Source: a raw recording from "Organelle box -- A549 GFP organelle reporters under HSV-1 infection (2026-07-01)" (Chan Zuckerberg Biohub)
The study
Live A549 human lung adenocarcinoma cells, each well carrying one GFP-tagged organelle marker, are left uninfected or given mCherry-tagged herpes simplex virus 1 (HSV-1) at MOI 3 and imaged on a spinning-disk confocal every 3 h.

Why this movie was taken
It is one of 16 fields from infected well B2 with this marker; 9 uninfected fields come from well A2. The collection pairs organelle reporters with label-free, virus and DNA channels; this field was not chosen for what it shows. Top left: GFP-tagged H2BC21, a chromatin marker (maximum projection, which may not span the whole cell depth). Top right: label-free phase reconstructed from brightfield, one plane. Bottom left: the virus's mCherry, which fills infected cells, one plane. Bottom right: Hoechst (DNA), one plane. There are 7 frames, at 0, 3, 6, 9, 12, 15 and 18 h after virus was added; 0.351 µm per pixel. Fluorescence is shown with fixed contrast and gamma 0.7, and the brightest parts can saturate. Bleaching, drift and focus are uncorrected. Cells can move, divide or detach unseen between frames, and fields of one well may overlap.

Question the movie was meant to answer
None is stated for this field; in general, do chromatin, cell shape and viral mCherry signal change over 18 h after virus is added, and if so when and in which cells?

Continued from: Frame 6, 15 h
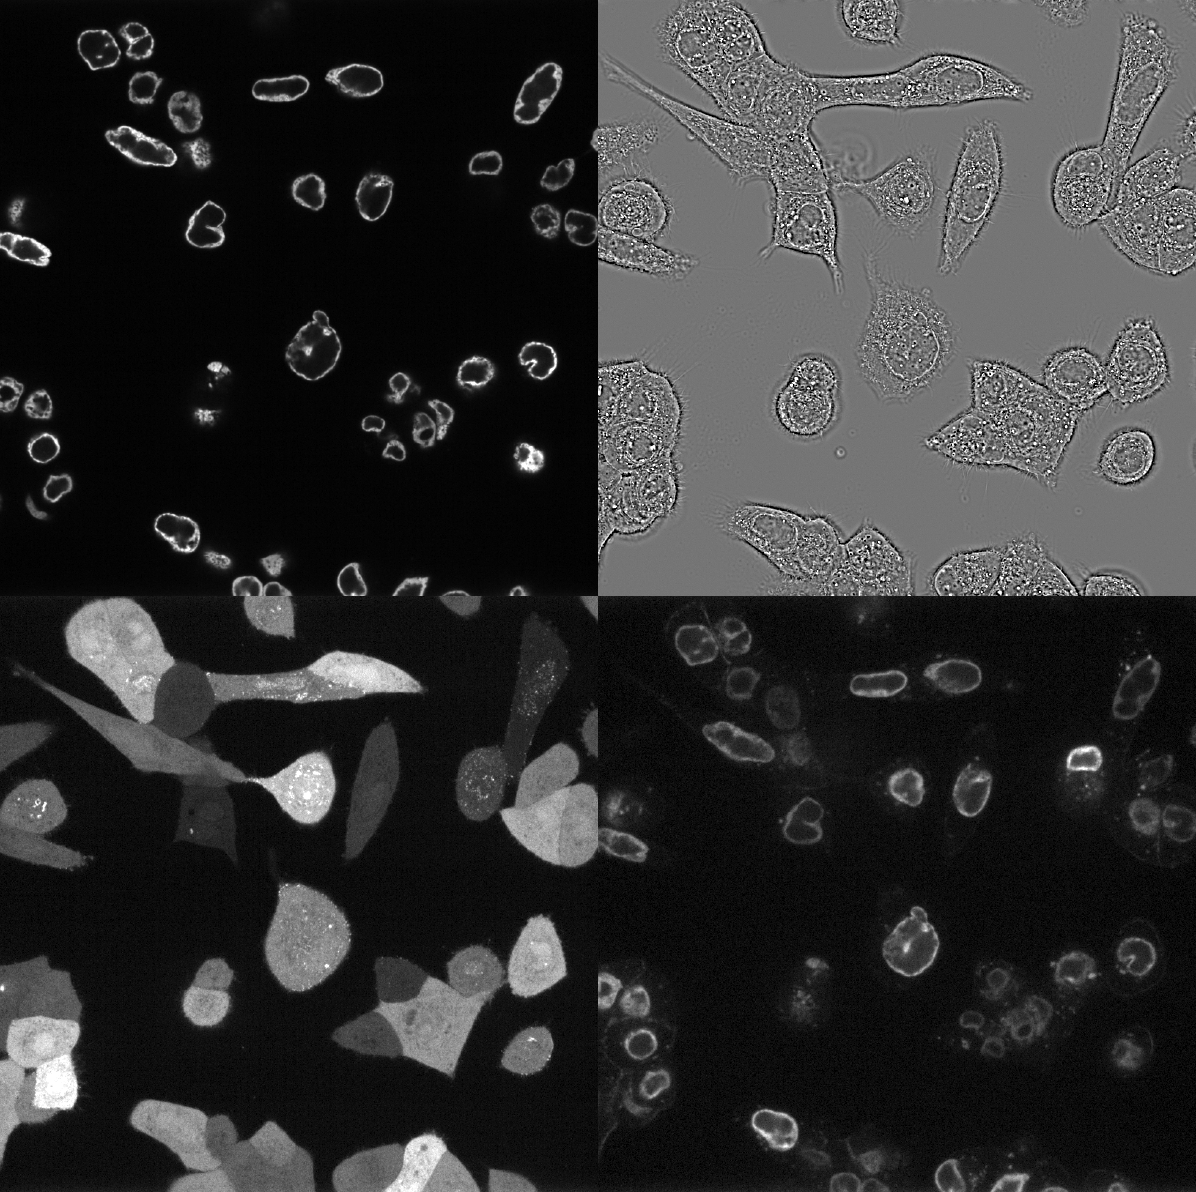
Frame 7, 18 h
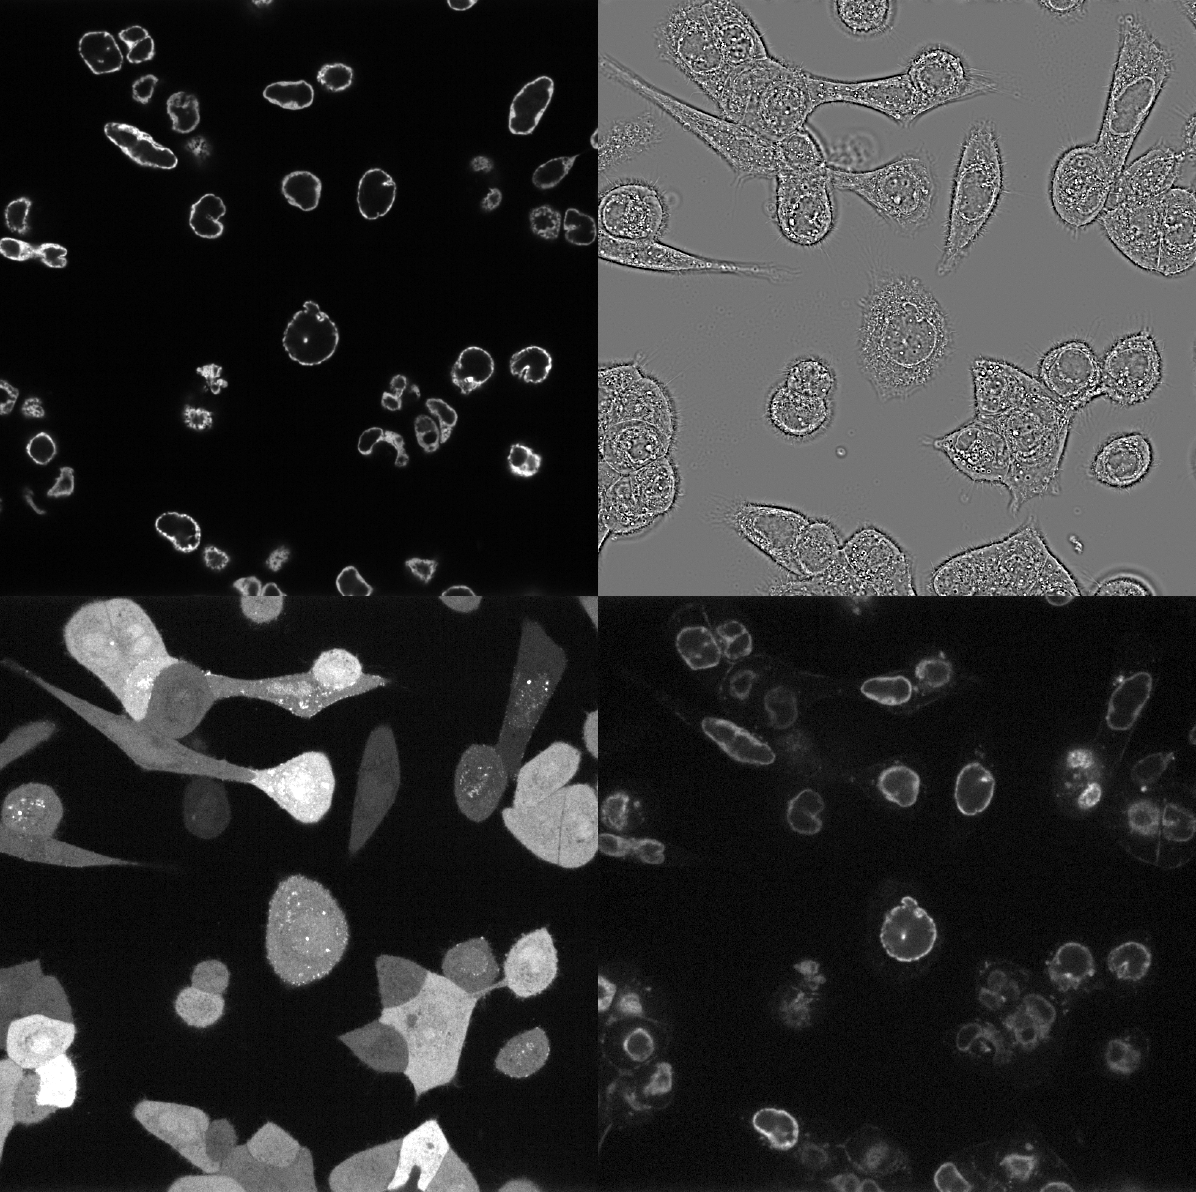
Late infection now brings a second, patchy round of contraction while infected nuclei keep their chromatin shells. The bright spindle at the end of the top chain collapses into a ball against its punctate neighbour, and its H2BC21 shell rounds with it, its profile falling from about 195 to 115 µm², partly perhaps because the rounded cell lifts its nucleus. The dim, footed cell below the top cluster also rounds. Loss of adhesion or cytoskeletal tension probably drives both, yet their differing mCherry levels suggest that reporter abundance does not set the timing. Meanwhile, a cell at the left edge extends a long tail and its nucleus narrows into a dumbbell, so shape control persists.

The large central cell loses its remaining tail, and the net-like flank of its chromatin rim resolves into a round outline, so that distortion was transient. The rim is not smooth, however: H2BC21 now forms beads separated by small gaps, which could be chromatin breaks or the limits of focus and resolution. In the Hoechst-bright cell, the compact rim gives way to two separate chromatin bodies, possibly nuclear fragmentation or two lobes cut by the optical plane.

mCherry rises only slightly overall, by about 15%, though some late cells still brighten two- to threefold. Most cells remain attached, without obvious widespread lysis.

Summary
HSV-1 delivers its genome to the nucleus and, as known from other work, builds replication compartments there that push host chromatin outward. At 0 h these A549 cells were spread, with meshed H2BC21 chromatin and no detectable mCherry. By 3 h about a dozen had contracted, leaving retraction fibres, although only one, with perhaps a second at the field edge, showed faint mCherry, and one had a chromatin rim. By 6 h mCherry was weakly detectable in about twenty cells, including most of those that contracted early, and many nuclei contained large chromatin-poor voids. From 6 to 9 h reporter expression rose roughly tenfold, and the large central nucleus changed from a mesh to a thin shell while swelling from about 245 µm² at 6 h to about 370 µm² at 12 h. Late responders, such as the elongated upper-right cell, followed at 12 h. By 15 h some multi-chambered nuclei had become single cavities, probably as compartments merged. Many contracted cells tapered or respread between 9 and 15 h, so the early rounding was not terminal. By 18 h a few had rounded again, but most stayed attached, with chromatin still at the nuclear edge.

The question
The movie clearly shows that all three features change, and two uninfected fields from well A2 show none of these changes: their cells stay spread, chromatin stays meshed and mCherry stays at background. Those fields also contain mitotic figures, and their nuclear profiles nearly double by 18 h, whereas no clear mitosis appears here, in line with the cell-cycle block known for HSV-1 (PMC5676043). Cell shape changes first, at 3 h, mostly before detectable mCherry. Chromatin displacement appears in one cell at 3 h, spreads through 6 and 9 h, and reaches nearly every clearly imaged nucleus by 12 h. mCherry is weak at 6 h, accelerates by 9 h, then rises unevenly and nearly levels off by 18 h. Late responders show displacement at 9 to 12 h while mCherry is faint; one faintly positive cell at 6 h kept even chromatin, so the order is not universal. Three-hour gaps and a fixed detection contrast limit exact ordering. The controls tie early contraction to the infected well, where a second field also contracts by 3 h and a third only by 6 h, but no marker identifies its cause. Small nuclear profiles in rounded cells are hard to read, because several nuclei left the imaged depth and reappeared as cells flattened.

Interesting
1. Reporter level and nuclear remodelling are loosely linked. The dim cell below the top cluster has chromatin voids by 6 to 9 h, yet at 18 h its mCherry is only about a fifth of the large central cell's. Reporter expression or viral protein synthesis may be limited after replication compartments form. I am fairly confident of the mismatch, not its cause. Tracking ICP4, ICP8 and a late protein alongside mCherry would test it.

2. The large central nucleus has a smooth chromatin rim at 9 h but a beaded one at 18 h; fine-scale H2BC21 variation along the rim about doubles. Gaps could open routes for capsids to reach the envelope, as X-ray tomography of infected nuclei proposes (PMC5378911). The beading is measurable in this nucleus, but confidence in capsid routes is low, because the visible gaps are far coarser than a capsid and focus could contribute. Super-resolution imaging of H2B, lamin and capsids would test it.

3. Bright mCherry puncta accumulate over or beside nuclei in the late-expressing upper-right cells, rising from about a dozen or fewer per cell at 12 h to about 40 at 15 h while diffuse mCherry also climbs two- to threefold. They could be lysosomal mCherry, aggregates or assembly sites. The puncta are clear; their identity is unknown. Lysosome, Golgi and capsid markers, with z-stacks, would distinguish these.

